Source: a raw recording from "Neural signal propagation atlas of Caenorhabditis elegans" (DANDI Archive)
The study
The authors stimulate head neurons of immobilized, awake C. elegans one at a time with a cell-sized two-photon spot, usually about every 30 s, while imaging calcium across the head. They ask how activity passes from each neuron to the others and how this compares with the anatomical wiring.

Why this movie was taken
It is an excerpt of one of many recordings (113 wild-type-background animals) made to build the atlas; it was not chosen for what it shows. Worm 43 is an L4 larva, strain AML462, with nuclear GCaMP6s (brighter = more calcium) and the light-activated actuator GUR-3/PRDX-2 throughout its neurons. Left: fluorescence; small spots are neuronal nuclei, and much larger blobs are probably not neurons. Right: dF/F against the first 7 s, orange up, blue down, saturating at ±100%, each frame averaged with the one before. Each frame is a maximum projection of about 25 planes, 2 per second, 0 to 58.49 s; depth is lost. No motion or bleaching correction; movement gives paired orange and blue edges. No scale. Pulses: M1, 7.2–7.7 s; an unidentified neuron, 38.0–38.5 s. A ring marks the aim from 3 s before, red during the pulse; a flash only then may be artefact.

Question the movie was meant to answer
Does calcium change in the targeted neuron or in others after each pulse, and if so where, when and in which direction?

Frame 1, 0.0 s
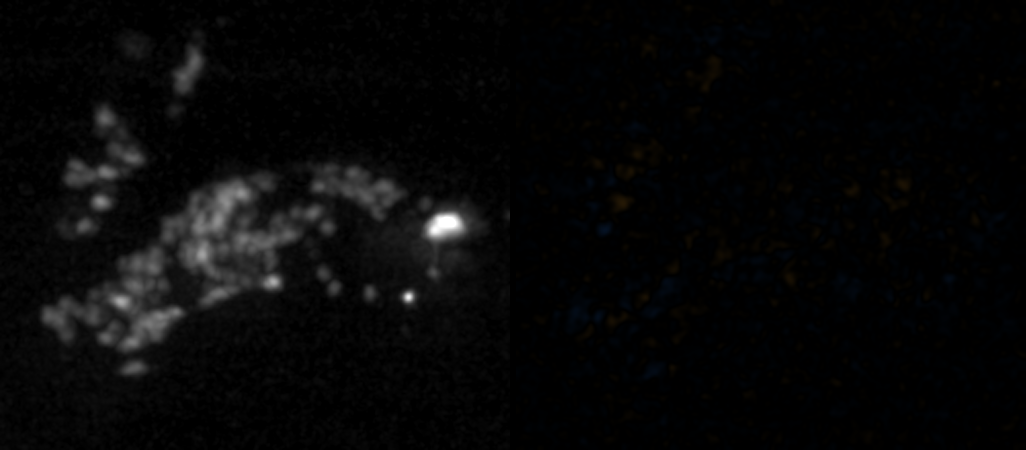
The head nervous system of an immobilized, awake L4 worm is at baseline, before any stimulus. Its neuronal nuclei pack into dense ganglia, with sparser nuclei trailing off at the edges. The very bright large body at one end is probably not a neuron. Head neurons signal mostly through graded potentials, using chemical synapses, gap junctions and extrasynaptic neuropeptides. When a neuron depolarizes, voltage-gated channels admit calcium; some of it reaches the nucleus and brightens GCaMP6s there, so the report is slower than the voltage itself.

The experiment will activate GUR-3/PRDX-2 in M1 at 7.2 s, and in an unidentified neuron at 38.0 s. M1 is a cholinergic pharyngeal motor neuron, implicated in other work in light-evoked spitting. The pharyngeal circuit's known wired link to the rest of the brain is narrow, through gap junctions between the I1 and RIP neurons, so any wider spread would be informative, though peptides could bypass that link.

For now, dF/F is near zero, with only faint, scattered rises and falls and no coordinated event. Resting brightness differs among nuclei, but that mixes expression, overlap in the projection and calcium, so it does not show which cells are active.

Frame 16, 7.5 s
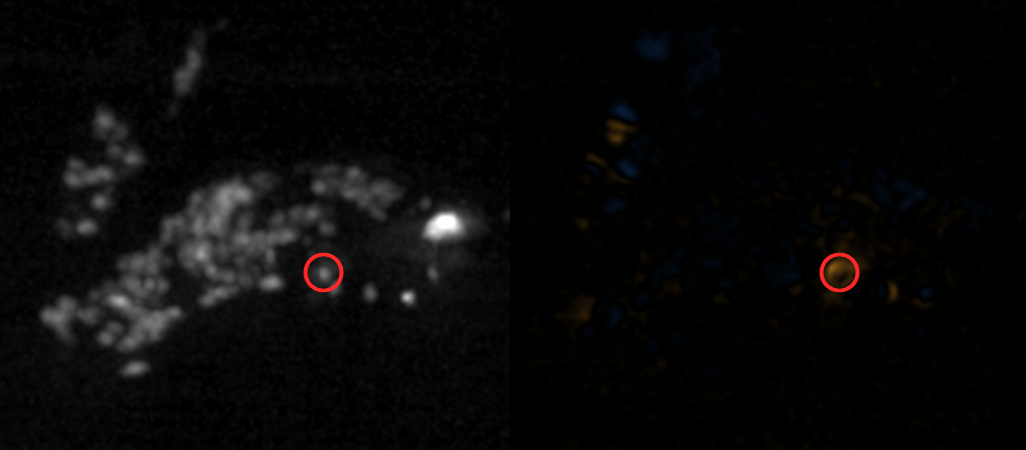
M1 is being stimulated now, and its nuclear GCaMP6s signal is above baseline for the first time, after showing no sustained change up to 6.0 s. GUR-3/PRDX-2 should be depolarizing M1 and opening its voltage-gated calcium channels. However, the rise coincides with the pulse and spreads as a haze beyond the nucleus, so some or all of it may be light from the stimulating laser. A true calcium rise should outlast the pulse, because nuclear calcium and GCaMP6s decay over seconds.

No other neuron shows a convincing response. Nuclei in the sparse group far from M1, and a few near M1, have paired rises and falls along their edges, which indicates that tissue shifted. M1 drives pharyngeal muscle, so a twitch is conceivable, but the same paired edges were already on M1 and its neighbours at 7.0 s, one sweep before the flash appeared, so the worm had probably begun to move on its own. A faint loss of signal in the outlying nuclei was already present at 6.0 s, so the pulse did not start that either; slight drift out of focus is likely.

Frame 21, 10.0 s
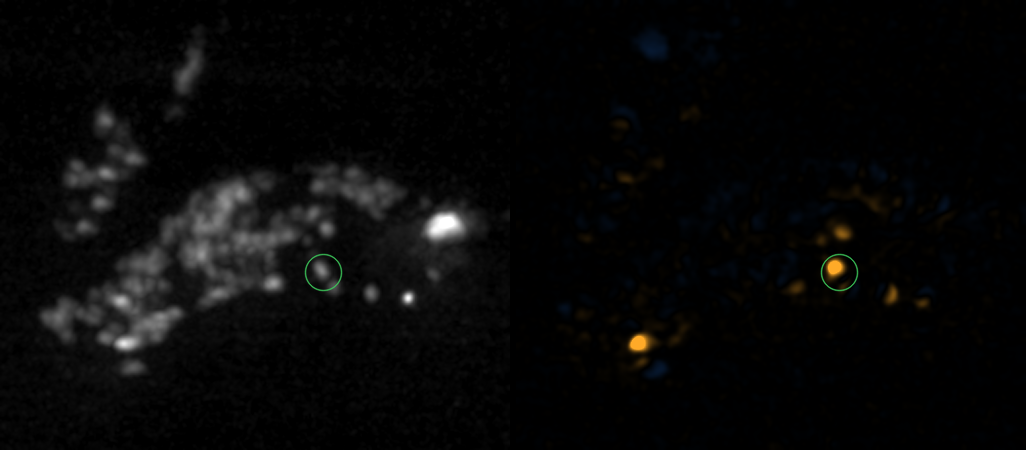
M1 now shows a real calcium response. The diffuse flash faded by 8.5 s, so it was mostly laser light, and the signal noted at 7.5 s was probably not calcium. A compact rise then appeared at the target by 9.0 s and saturated the dF/F scale by 9.5–10.0 s, with raw fluorescence nearly three times baseline by then. That delay fits slow GUR-3/PRDX-2 activation, calcium entry and its spread into the nucleus. The rise sits slightly off the aim and has a faint dark edge because M1's nucleus shifted a little.

A second neuron, at the far end of the main ganglion mass, rose slightly ahead of M1: its signal left baseline at 8.5 s and had nearly doubled by 9.0 s, when M1 was only beginning to climb, so it leads M1's nuclear signal by about half a second to a second. That order does not fit a simple relay read from the nuclei, but M1's voltage could have changed well before its nuclear calcium, so M1 could still have driven it through wiring or peptides. It may also be spontaneously active; one trial cannot tell. A nucleus beside M1 brightens more weakly from 9.5 s, while crescent-shaped rises elsewhere look like movement. Most neurons stay near baseline.

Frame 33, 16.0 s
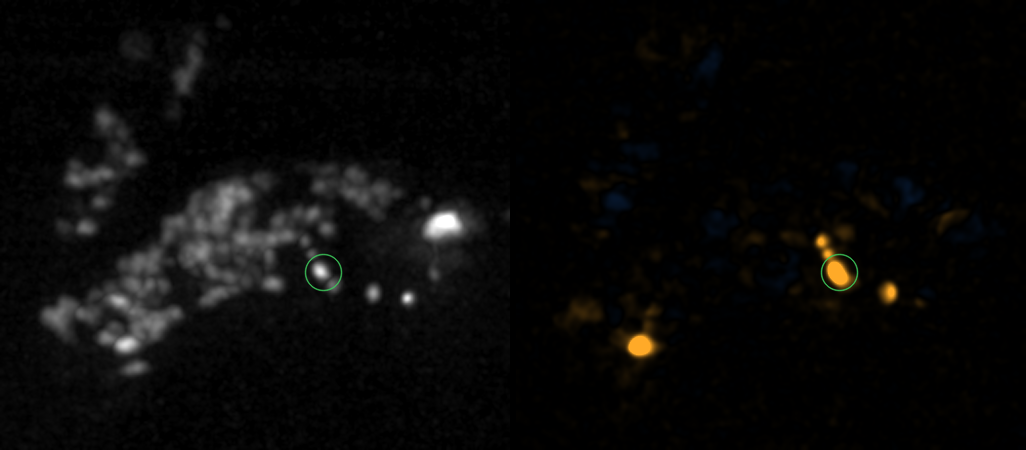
M1 stays strongly active: its raw fluorescence keeps climbing until about 15 s, to between four and five times baseline, and is still high at 16 s, more than 8 s after the pulse. That outlasts any laser flash and probably reflects prolonged GUR-3/PRDX-2 signalling plus slow nuclear calcium clearance. The neuron at the far end of the main ganglia also stays high, so its rise was no brief spontaneous blip, though its cause remains open.

More cells now join, a second or two after M1. An isolated nucleus beyond M1, which earlier looked like a movement crescent, becomes a round rise by about 11 s, roughly doubles, and is strong at 16 s, so it probably is a calcium response. Two small spots in line with M1, barely visible at rest, strengthen from about 10–11 s and are obvious by 13 s. They may be neighbouring neurons, recruited by M1 or caught by the stimulus and slow to respond, or indicator in an M1 process: M1's axon runs forward from its cell body in the terminal bulb (PMC3815062), and the spots lie on the side of M1 toward the dense ganglia. The weaker nucleus beside M1 peaked near 12 s and has fallen to about half that rise. Most neurons stay near baseline, arguing against head-wide arousal.

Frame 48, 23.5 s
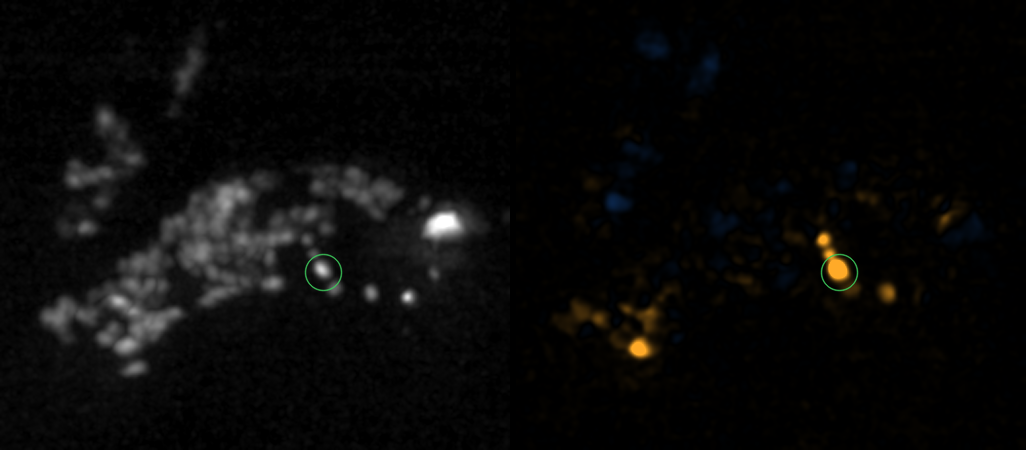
The stimulated circuit is now recovering. M1's raw GCaMP6s signal falls unsteadily from its 15–16 s level but is still about four times baseline at 23.5 s, 16 s after the pulse; dF/F is saturated, so it hides this decline. Calcium entry is probably waning while pumps and exchangers clear the remainder. The far-end neuron recovers fastest, losing almost half of its rise, mostly after about 19–20 s. The isolated nucleus beyond M1 slips only slowly until about 22 s and keeps about two-thirds of its rise at 23.5 s; its crescent shape at 18.5 s shows that movement contributes. The weaker nucleus beside M1 is back at baseline by about 22 s.

The two small spots in line with M1 hold nearly steady. That weakly favours separate, slowly clearing cells over an M1 process, but does not settle it.

Around the far-end neuron, a patchy weak rise extends into neighbouring nuclei by 23.5 s. Its irregular, edge-like form suggests tissue shift as much as recruitment. Among the outlying nuclei, one has gradually lost about half its signal while several neighbours hold theirs. Its decline began before M1's pulse, so M1 did not start it, and bleaching, which would dim the whole group, is a poor explanation; drift out of the imaged depth or a spontaneous fall in calcium remains possible.

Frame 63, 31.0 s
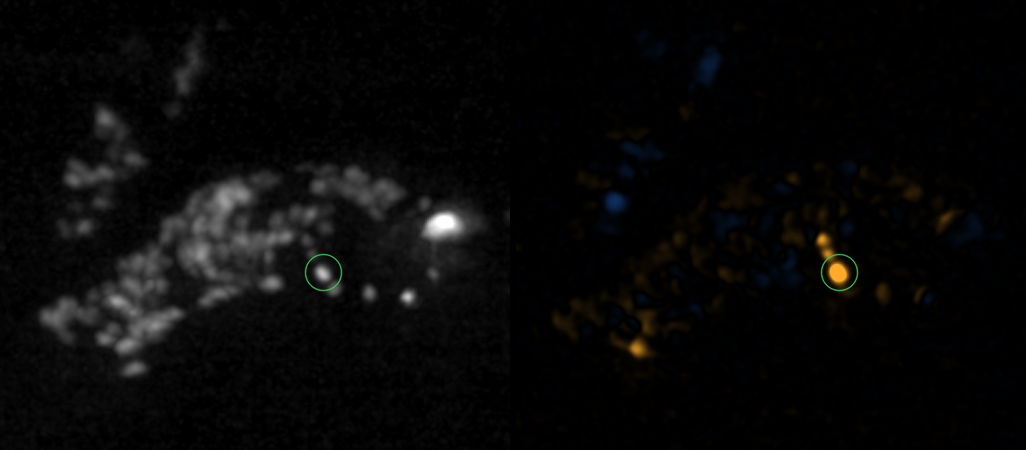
The responding neurons are recovering at different rates, with M1 the slowest. By 31 s the isolated nucleus beyond M1 keeps only about a quarter to a third of its peak rise and the far-end neuron a similar share, with a brief rebound at 28.5 s that is no larger than movement flicker. M1 dims only slightly and stays near four times its baseline some 24 s after the pulse. The others therefore do not simply follow M1's nuclear calcium: M1's output may already have ended while its larger load clears, their synapses or channels may have adapted, or their activity may be independent.

The two small spots in line with M1 also weaken together, mainly by 26–27 s, so their steadiness no longer favours separate cells over an M1 process. The patchy rise around the far-end neuron fades and returns, supporting tissue shift over recruitment.

A few nuclei in the ganglion toward the large bright body brighten together from about 23–25 s and hold about a third above baseline. This comes some 16 s after the pulse, and those nuclei had dimmed beforehand, so a depth shift is at least as likely as late recruitment. M1 will not be fully reset at this rate when the next pulse arrives.

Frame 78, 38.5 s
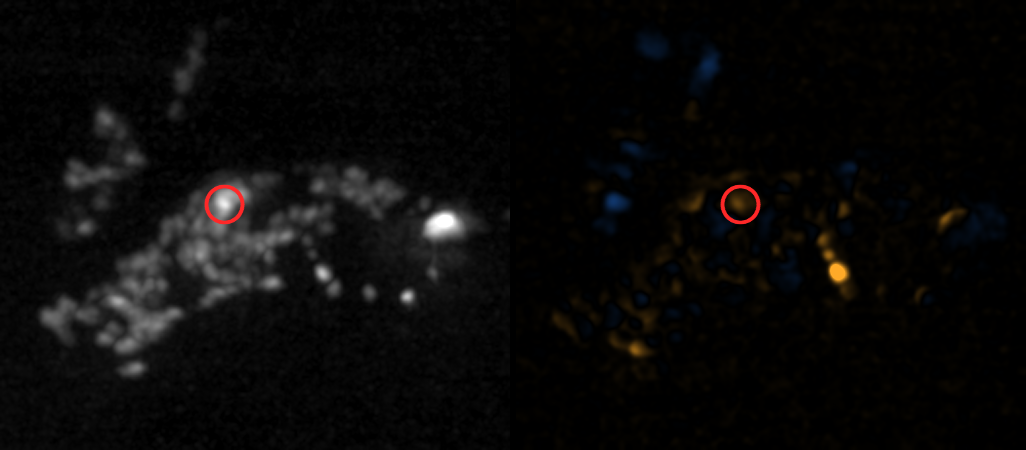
The second target, an unidentified neuron in the dense ganglia, is being stimulated now. Its site sat slightly below baseline before the pulse and rises weakly during it, with raw fluorescence clearly brighter at the aim. M1 showed first a laser flash and then a delayed calcium rise, so this signal alone cannot show that the neuron has responded. A compact rise outlasting the pulse would. The target is also crowded by overlapping nuclei in the projection, so a neighbour could contribute. The faint rises beside it are patchy and edge-like, with no convincing recruitment yet.

The earlier response has not ended. M1's responding area shrinks, but M1 remains saturated some 31 s after its own pulse, and the two spots in line with it also persist. The far-end neuron has decayed to a weak rise. Any later change in these cells must therefore be judged against this declining background, and fresh activation would have to reverse the decline.

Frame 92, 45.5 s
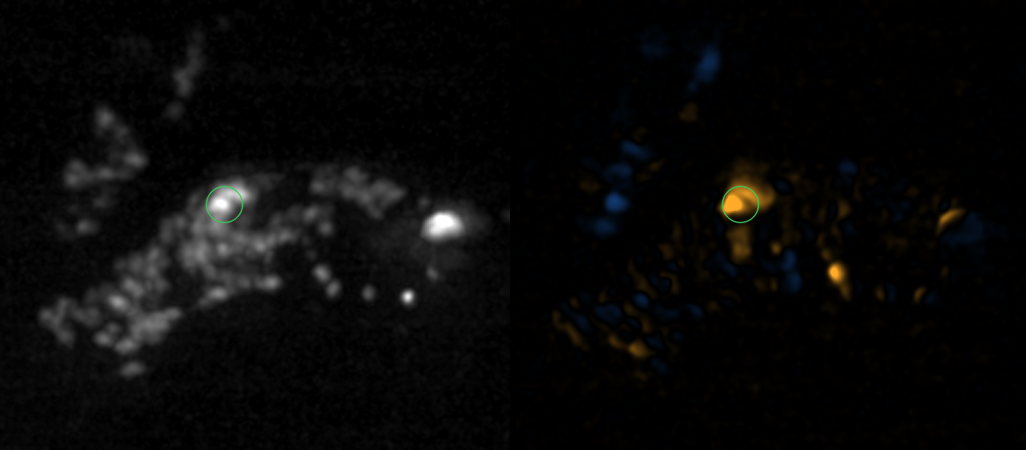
The second target site now shows a real calcium response, one that starts about as promptly as M1's but climbs more slowly. The flash was gone by 39.5 s, so the brightening noted at 38.5 s was probably laser light. A weak rise emerged at one side of the aim by about 40 s, some 2 s after the pulse began, reached roughly 40% above baseline by 41–41.5 s, doubled by 43 s, and saturated dF/F in a compact spot by 44.5 s. M1 needed only about 3 s from its pulse to reach half its peak, against about 5 s or more here. Less actuator or an off-centre hit could make GUR-3/PRDX-2 depolarize the cell slowly; delayed input from neighbours or spontaneous activity remains possible.

A broader rise beside the compact spot follows about 2 s behind it, which suggests that two overlapping nuclei are active, through coupling or shared stimulation, but scattered light could contribute. A weaker band running from the target into the ganglion grows in parallel, so it may be a process or adjacent cells.

M1 and its two in-line spots dim further at 45.5 s, though a similar dip in M1 at 39.5 s reversed. No distant neuron clearly responds.

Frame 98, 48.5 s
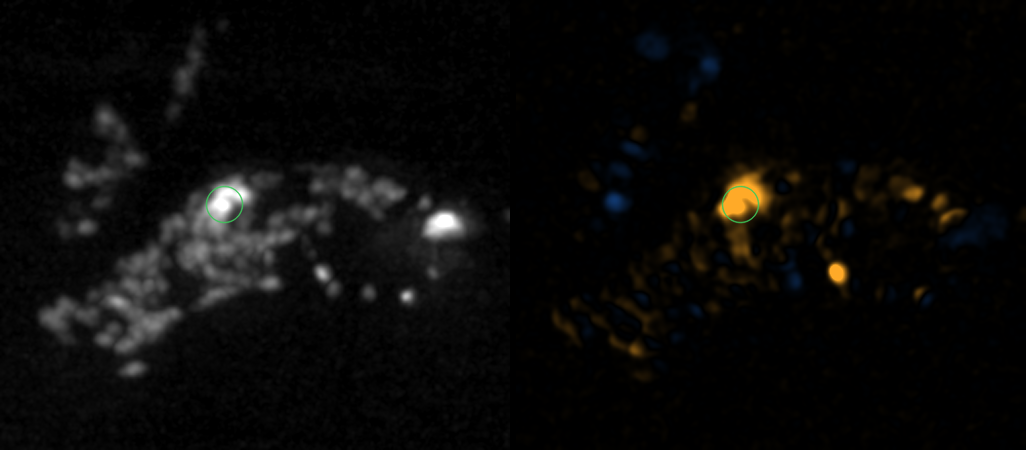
The second target's calcium response is still building 10 s after its pulse, and it now involves both parts of the site. The broader region beside the compact spot strengthens sharply from about 46 s, and by 47–48.5 s both saturate dF/F. The notch between them persists, supporting two overlapping nuclei over a simple halo. Prolonged GUR-3/PRDX-2 signalling, coupling or mutual excitation could sustain this. The band into the ganglion barely changes as the target grows, so it is not simply scattered light.

M1 dips for about a second around 45.5–46 s and by 47.5 s has only returned to its level of a few seconds earlier, so this is no fresh activation. The in-line spots do not follow it back up, and edge-like rises spread, so a tissue or focus shift is the likelier cause than input from the target.

Three other places brighten from about 46–46.5 s: the rim of the ganglion toward the large bright body, a small isolated nucleus just beside that body, which nearly doubles by 48.5 s, and a small nucleus next to the target. The isolated nucleus rises without a matching loss on its other side, so it is the best distant candidate for a late follower. Yet all three start together, at the moment M1 flickers, so a common depth shift could also produce them.

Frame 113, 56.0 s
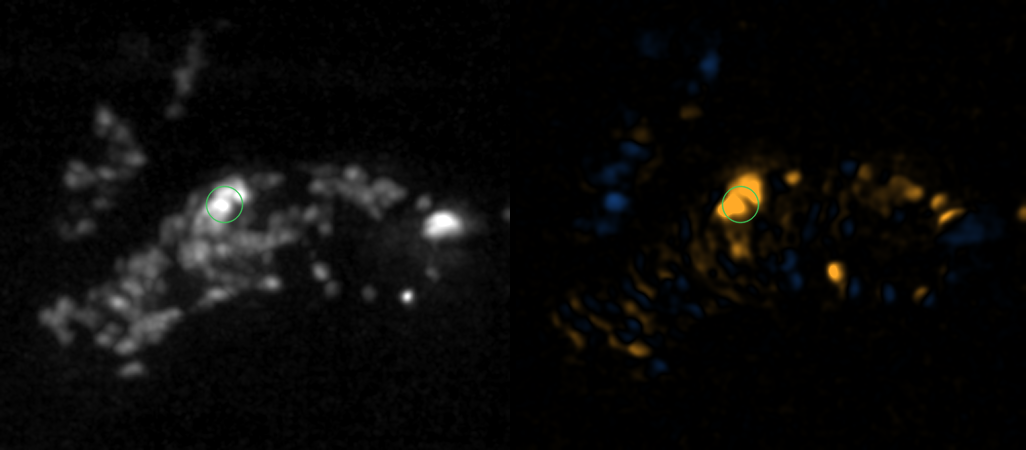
The second target's calcium response has levelled off rather than recovered. Both parts of the site stay saturated in dF/F 18 s after the pulse and their brightest raw signal is also at the top of the display, but the unsaturated surround has been nearly flat since about 48–50 s, so calcium entry and clearance may be roughly balanced. The haze around the broader part retracts by 55–56 s while its core and the notch remain, which further supports two overlapping nuclei. The band into the ganglion resolves into a small spot at its far end, perhaps another nucleus.

M1 shrinks by 50–51 s, briefly swells at 52 s, then falls again and is much dimmer in raw fluorescence by 56 s. These swings fit tissue or focus shift on a slow decline better than reactivation by the target.

The isolated nucleus beside the large bright body keeps climbing to about 53 s, to well over twice its baseline, and stays high at 56 s. The small nucleus beside the target also continues to strengthen, although its site had already brightened somewhat from about 25 s, before this pulse. Both are possible late followers, with slow drift the main alternative. The ganglion rim nearer the large body peaks near 52 s and weakens, and the crescent paired with a loss on the large body itself is movement.

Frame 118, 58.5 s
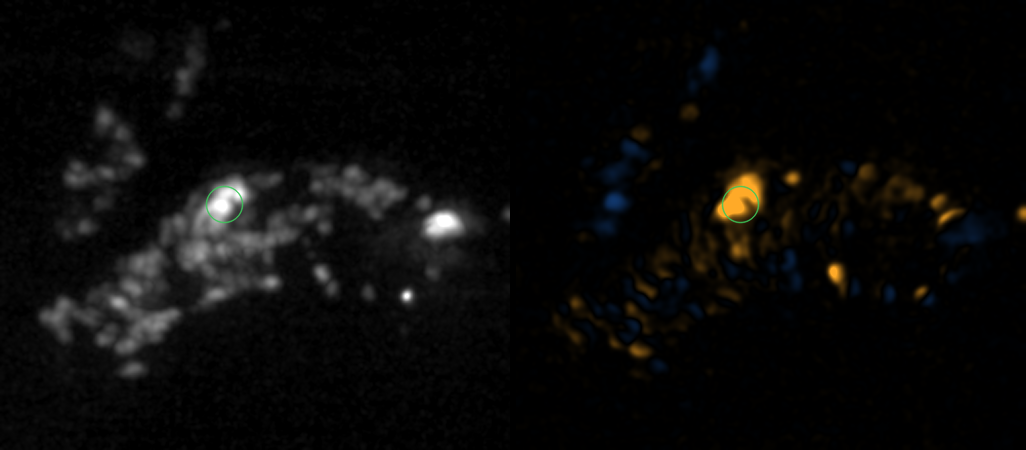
The second target's response largely holds its plateau to the end of the recording, some 20 s after its pulse. The compact part stays steady, while the broader part has lost perhaps a fifth to a quarter of its rise since about 53 s, which may be the start of recovery or a small tissue shift. Continued GUR-3/PRDX-2 signalling or coupling between the two probably sustains the response, though saturation at the cores could hide a change. The follower beside the target and the isolated nucleus beside the large bright body are still raised, the latter below its peak, while the spot at the end of the band only wavers.

M1 swells slightly around 57 s and shrinks again by 58.5 s, a fluctuation no larger than earlier movement flicker. It is still nearly three times its own baseline 51 s after its pulse.

No new neuron joins. Two of the outlying spots sit at about a third and a half of their starting signal, but nearly all of that loss preceded the second pulse, which does not suggest inhibition by the target. Overall, both targets responded after a delay; M1's pulse was followed by rises in a few other cells, the second by rises beside the target and in a few slower, less certain candidates. One trial each cannot establish that the targets caused those rises.

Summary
Head neurons signal through graded potentials, wired synapses and diffusing peptides. Here GUR-3/PRDX-2 depolarizes a chosen neuron, and nuclear GCaMP6s reports the resulting calcium slowly. The head was quiet until M1's pulse at 7.2 s. After the laser flash faded, M1's calcium rose by about 9 s, peaked near 15 s at four to five times baseline and declined slowly; it was still nearly three times baseline at 58.5 s. A neuron at the far end of the main ganglia rose half a second to a second before M1's nuclear signal but recovered sooner. A nucleus beside M1 rose briefly from 9.5 s. Two spots in line with M1 and an isolated nucleus beyond it joined from about 10–11 s; the isolated nucleus reached baseline only at about 37–40 s. The second target, pulsed at 38.0 s, began to rise by about 40 s, a delay similar to M1's, but climbed more slowly, saturating dF/F by 44.5 s and largely on a plateau at the end. Its response involved two probable overlapping nuclei. Most other neurons stayed near baseline, so neither pulse caused head-wide arousal. Prolonged actuator signalling and slow clearance probably explain the long responses.

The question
Partly answered. Calcium rose at both targets after a delay that separates it from the flash: M1 from about 9 s (16.0 and 31.0 s frames), the second site from about 40 s (45.5 and 58.5 s frames), although crowding there leaves uncertain which nucleus was hit. In other recordings of this dataset the flash likewise vanishes by the next sweep or two, and targets that respond climb over seconds, while some do not respond visibly. Around M1's pulse, calcium also rose in the far-end neuron, and then in the nucleus beside M1 and the isolated nucleus (16.0 s). After the second pulse, the region beside the target rose, and from about 46 s a small nucleus next to it and an isolated nucleus near the large bright body brightened (56.0 s); these late rises start together and a depth shift could contribute. No convincing decrease followed either pulse. Two outlying spots dimmed by about half to two-thirds, but from before M1's pulse and while several neighbours held steady, so drift or spontaneous change fits better than bleaching or evoked inhibition. With one trial each and no unstimulated control of this animal, causation is unproven.

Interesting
1. The far-end neuron rises slightly before M1's nuclear signal, yet recovers faster. This could be rapid coupling that adapts, with M1's nucleus lagging its voltage, or coincident spontaneous activity. The rise is highly likely to be real, but its link to M1 is uncertain. Repeated M1 pulses, sham pulses and *unc-31* mutants, which have impaired dense-core vesicle release, would test chance and peptide signalling.

2. The second target starts as promptly as M1 but takes about 5 s or more to reach half its rise, against about 3 s for M1, and its broader part follows the compact part by about 2 s. Both then stay high for over 10 s. They may be coupled and self-sustaining, or both caught by the spot. Confidence in two nuclei is moderate, in coupling low. Single-plane analysis, identification with NeuroPAL and offset pulses would distinguish these.

3. The two spots in line with M1 strengthen after it, fade and are nearly lost by the end, while M1 remains clearly raised. They may be indicator in M1's process, whose axon runs forward from the terminal bulb (PMC3815062), or separate neurons; confidence is low. Labelling M1 alone with a cytoplasmic marker, with motion-corrected 3D tracking, would decide.

